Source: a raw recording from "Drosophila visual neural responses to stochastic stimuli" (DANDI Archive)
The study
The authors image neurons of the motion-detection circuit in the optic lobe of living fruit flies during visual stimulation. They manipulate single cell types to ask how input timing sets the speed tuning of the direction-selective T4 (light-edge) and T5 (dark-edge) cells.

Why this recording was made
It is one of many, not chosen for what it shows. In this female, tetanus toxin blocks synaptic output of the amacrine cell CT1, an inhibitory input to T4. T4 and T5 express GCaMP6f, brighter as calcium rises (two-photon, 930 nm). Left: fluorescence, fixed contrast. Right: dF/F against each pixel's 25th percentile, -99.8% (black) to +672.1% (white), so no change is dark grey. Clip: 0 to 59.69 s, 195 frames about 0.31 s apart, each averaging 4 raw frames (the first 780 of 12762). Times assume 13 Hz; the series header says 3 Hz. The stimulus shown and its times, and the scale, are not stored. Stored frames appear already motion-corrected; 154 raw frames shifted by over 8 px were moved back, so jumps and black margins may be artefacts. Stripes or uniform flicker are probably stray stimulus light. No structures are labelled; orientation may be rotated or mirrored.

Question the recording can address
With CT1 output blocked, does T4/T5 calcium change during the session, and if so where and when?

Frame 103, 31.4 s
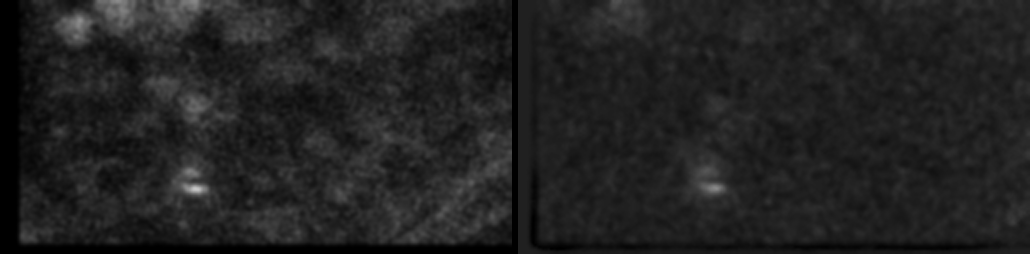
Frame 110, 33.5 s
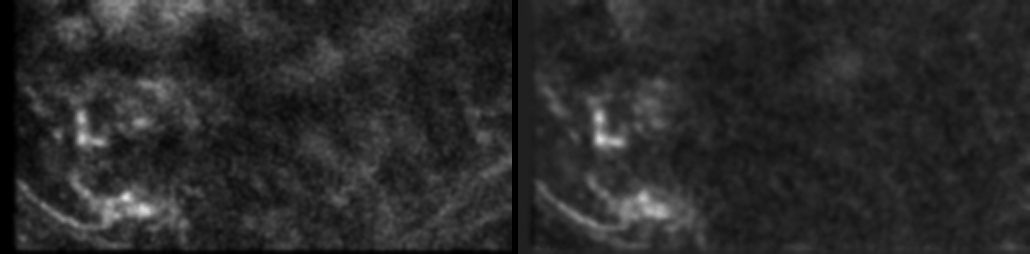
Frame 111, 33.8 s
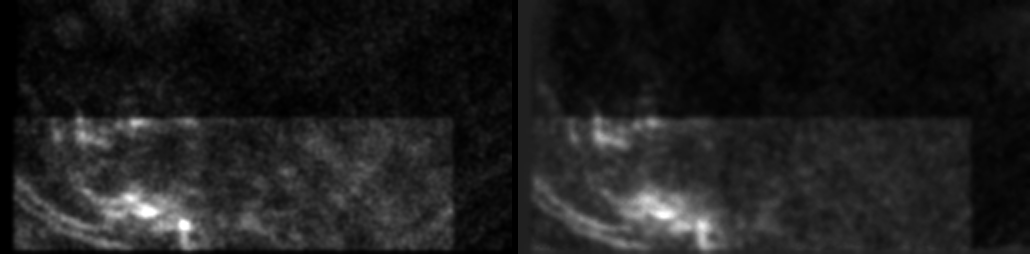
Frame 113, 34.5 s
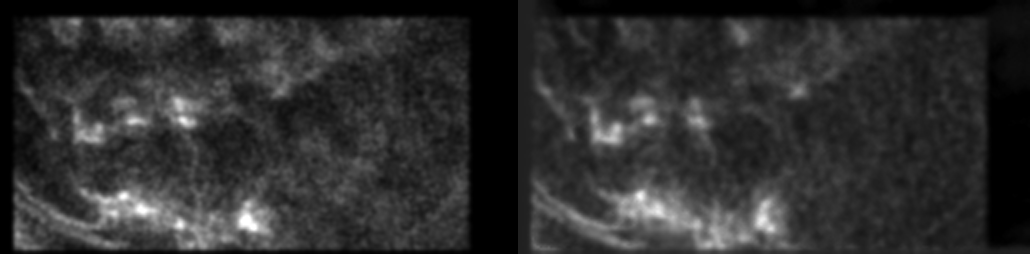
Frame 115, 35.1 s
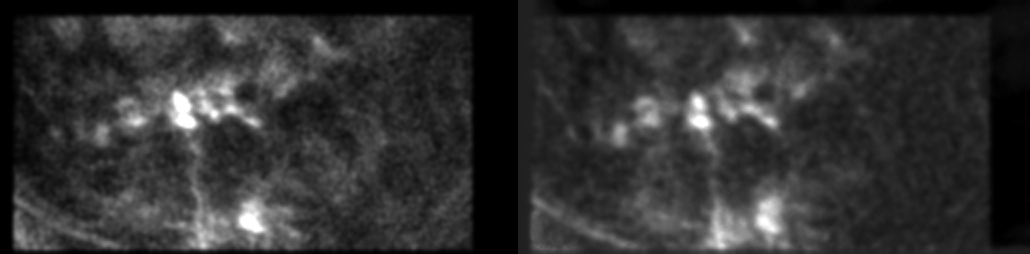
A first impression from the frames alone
The burst and sweep phases light different depths of the same columns. Seen: at 25.5-27.1, 31.4, 51.1 and 52.6 s (and earlier at 6.8 s) the central lower site lies clearly nearer the middle of the slice than the lower patch active in the sweeps at 10.2-10.8, 35.1 and 59.7 s. The upper burst cluster is likewise offset from the sweep's compact pair. The rounded profile near the upper border holds its place in the aligned images, so simple in-plane drift is a poor explanation. Established: adjacent lobula plate layers hold T4/T5 terminals tuned to opposite directions, and T4 and T5 dendrites lie in different neuropils. Inference: the two phases may drive different direction-tuned layers, or different proportions of T4 and T5, so one column would switch layer within a cycle. The notes treat both phases as the same two levels. A focus shift locked to the stimulus could mimic this.

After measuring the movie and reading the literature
Two response phases light neighbouring layers of fly motion centre
In one fly with an inhibitory cell type silenced, three strong waves and four weaker events lit different depths of the same motion-sensing tissue, most simply the known stack of layers tuned to different motion directions, and an unmanipulated fly showed a similar switch.

What is missing comes first: the cause could not be tested directly, because there is no stimulus log, layer marker or z-stack, and a test for reversed travel in the bursts was not significant. The claim concerns one fly.

T4 and T5 neurons report moving edges, and each sends its terminal to one of four lobula plate layers according to preferred direction (established; stated in PMC5582866). In this fly, with CT1 output blocked, three strong sweeps and four weaker events occupy different depths over the same central columns. At the lower level the deeper band wins in 26 of 26 sweep frames and 0 of 38 burst frames. At the upper level it wins in 20 of 20 and 1 of 18, but the third burst is scattered, and columns left of x 160 then use the sweep's depth. So the lower switch is clean and the upper one has exceptions.

Drift does not explain it: event means register within 3 px vertically, against offsets of 38 and 50 px. Axial movement is unlikely but not excluded; burst 3 and sweep 3 match the reference equally well while differing by about 54 px. A rounded profile, probably a cell body, brightens in bursts and not in sweeps, but not in every burst and not from the start of burst 3, so it is weak evidence for different cells.

Processing could not readily create the split. Averaging four raw frames blurs fast movement and can splice shifted images, but cannot put the two phases at separate, repeating depths. The dF/F baseline affects amplitude more than position, and the fluorescence panel shows the same offset. The clip holds only 780 of 12762 raw frames, so how often the switch occurs is unknown. The control maps are maximum projections; per-frame positions agree.

The likeliest explanation is ordinary layer selectivity. In an unmanipulated Mi1-driver fly, two of two upward waves light one band and two of two downward waves the adjoining one; maps correlate 0.62 and 0.48 within a direction and at or below 0.02 between. Depth switching therefore does not need CT1 block. The Mi1-Slo fly is only suggestive, and the other two CT1-TNT flies could not be scored.

Contrast remains a confound: in other sessions stray light rises near the times of sweeps and falls near bursts. All three sweeps here run the same way, unlike the control's alternation. A different mix of T4 and T5 is untested.

The source paper could not be opened; its abstract does not discuss layers. The direction-by-layer map is in print. The observation is real, its likely cause known, and interest is low.

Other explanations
1) Light-edge versus dark-edge responses (T4 versus T5) as the main cause, about 14%. For: sweeps fall near stray-light rises in other sessions (about frames 37 and 112) and bursts near falls (about 80 and 155), if the schedule is shared. Also for: all 3 sweeps here use the same layers and direction, whereas the Mi1 control reverses between its first and second rise, so direction does not follow the same order in the two flies. Against: in the Mi1 control, rise and fall events moving the same way share a band, 2 of 2 pairs.
2) Stimulus-locked axial movement, about 8%. For: 154 raw frames were displaced; soma match fell to 0.84 in sweep 2; soma brightness is below baseline in sweep 2 and early burst 3. Against: burst 3 and sweep 3 match the same reference equally well (soma r 0.97 and 0.96; right texture 0.91 and 0.90), yet their depths differ by about 54 px.
3) In-plane drift or frame splicing, about 1%. Shifts are a few px and the two offsets differ.
4) Spontaneous local activity, about 2% overall. It may explain the event at frames 100-107, fixed at x about 197, but not the broad bursts.

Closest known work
Nearest: PMC5582866 (opened at passages). It states that T4 and T5 subtypes project by preferred direction to lobula plate layers 1-4, citing Maisak et al. 2013. Same: a direction-by-depth map shared by T4 and T5. Differs: intact CT1, known stimuli. Left as new: only that depth segregation of two response phases is visible in one CT1-TNT fly.
PMC5047565 (opened at passages): two-photon imaging of T4/T5 terminals; cardinal motion activates specific sublayers and diagonal motion overlaps the two component regions. Same: direction-dependent sublayers, and a possible reason why two layers light together. Differs: gratings, GCaMP5, no CT1 block.
PMC13211874 (opened at passages): ON and OFF edges in four directions identify T4/T5 terminals; blocking C2/C3 affects direction selectivity. Differs: other inhibitory cells blocked.
Maisak et al. 2013 was not opened.

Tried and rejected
Drift: four windows registered per frame, with a synthetic-shift check; rejected. Focus change: event-mean texture compared with one reference; unlikely, not excluded. Opposite travel in bursts: not significant. Cell-body response as proof of different cells: weakened. It is high in 10 of 12 frames of burst 1 (87-130%), weak in burst 2 (12-45%), absent in frames 21-25 and in the first 5 frames of burst 3 (-43 to -27%) before rising up to 174%; at most 19% in sweeps. Mi1-Slo as a firm repeat: within-frame registration r was mostly 0.5-0.6, and the later waves also move in x, so it was downgraded. Reading stimulus light in the main movie: mixed with neural signal. Scoring layers in two other CT1-TNT flies: no clear laminar axis.

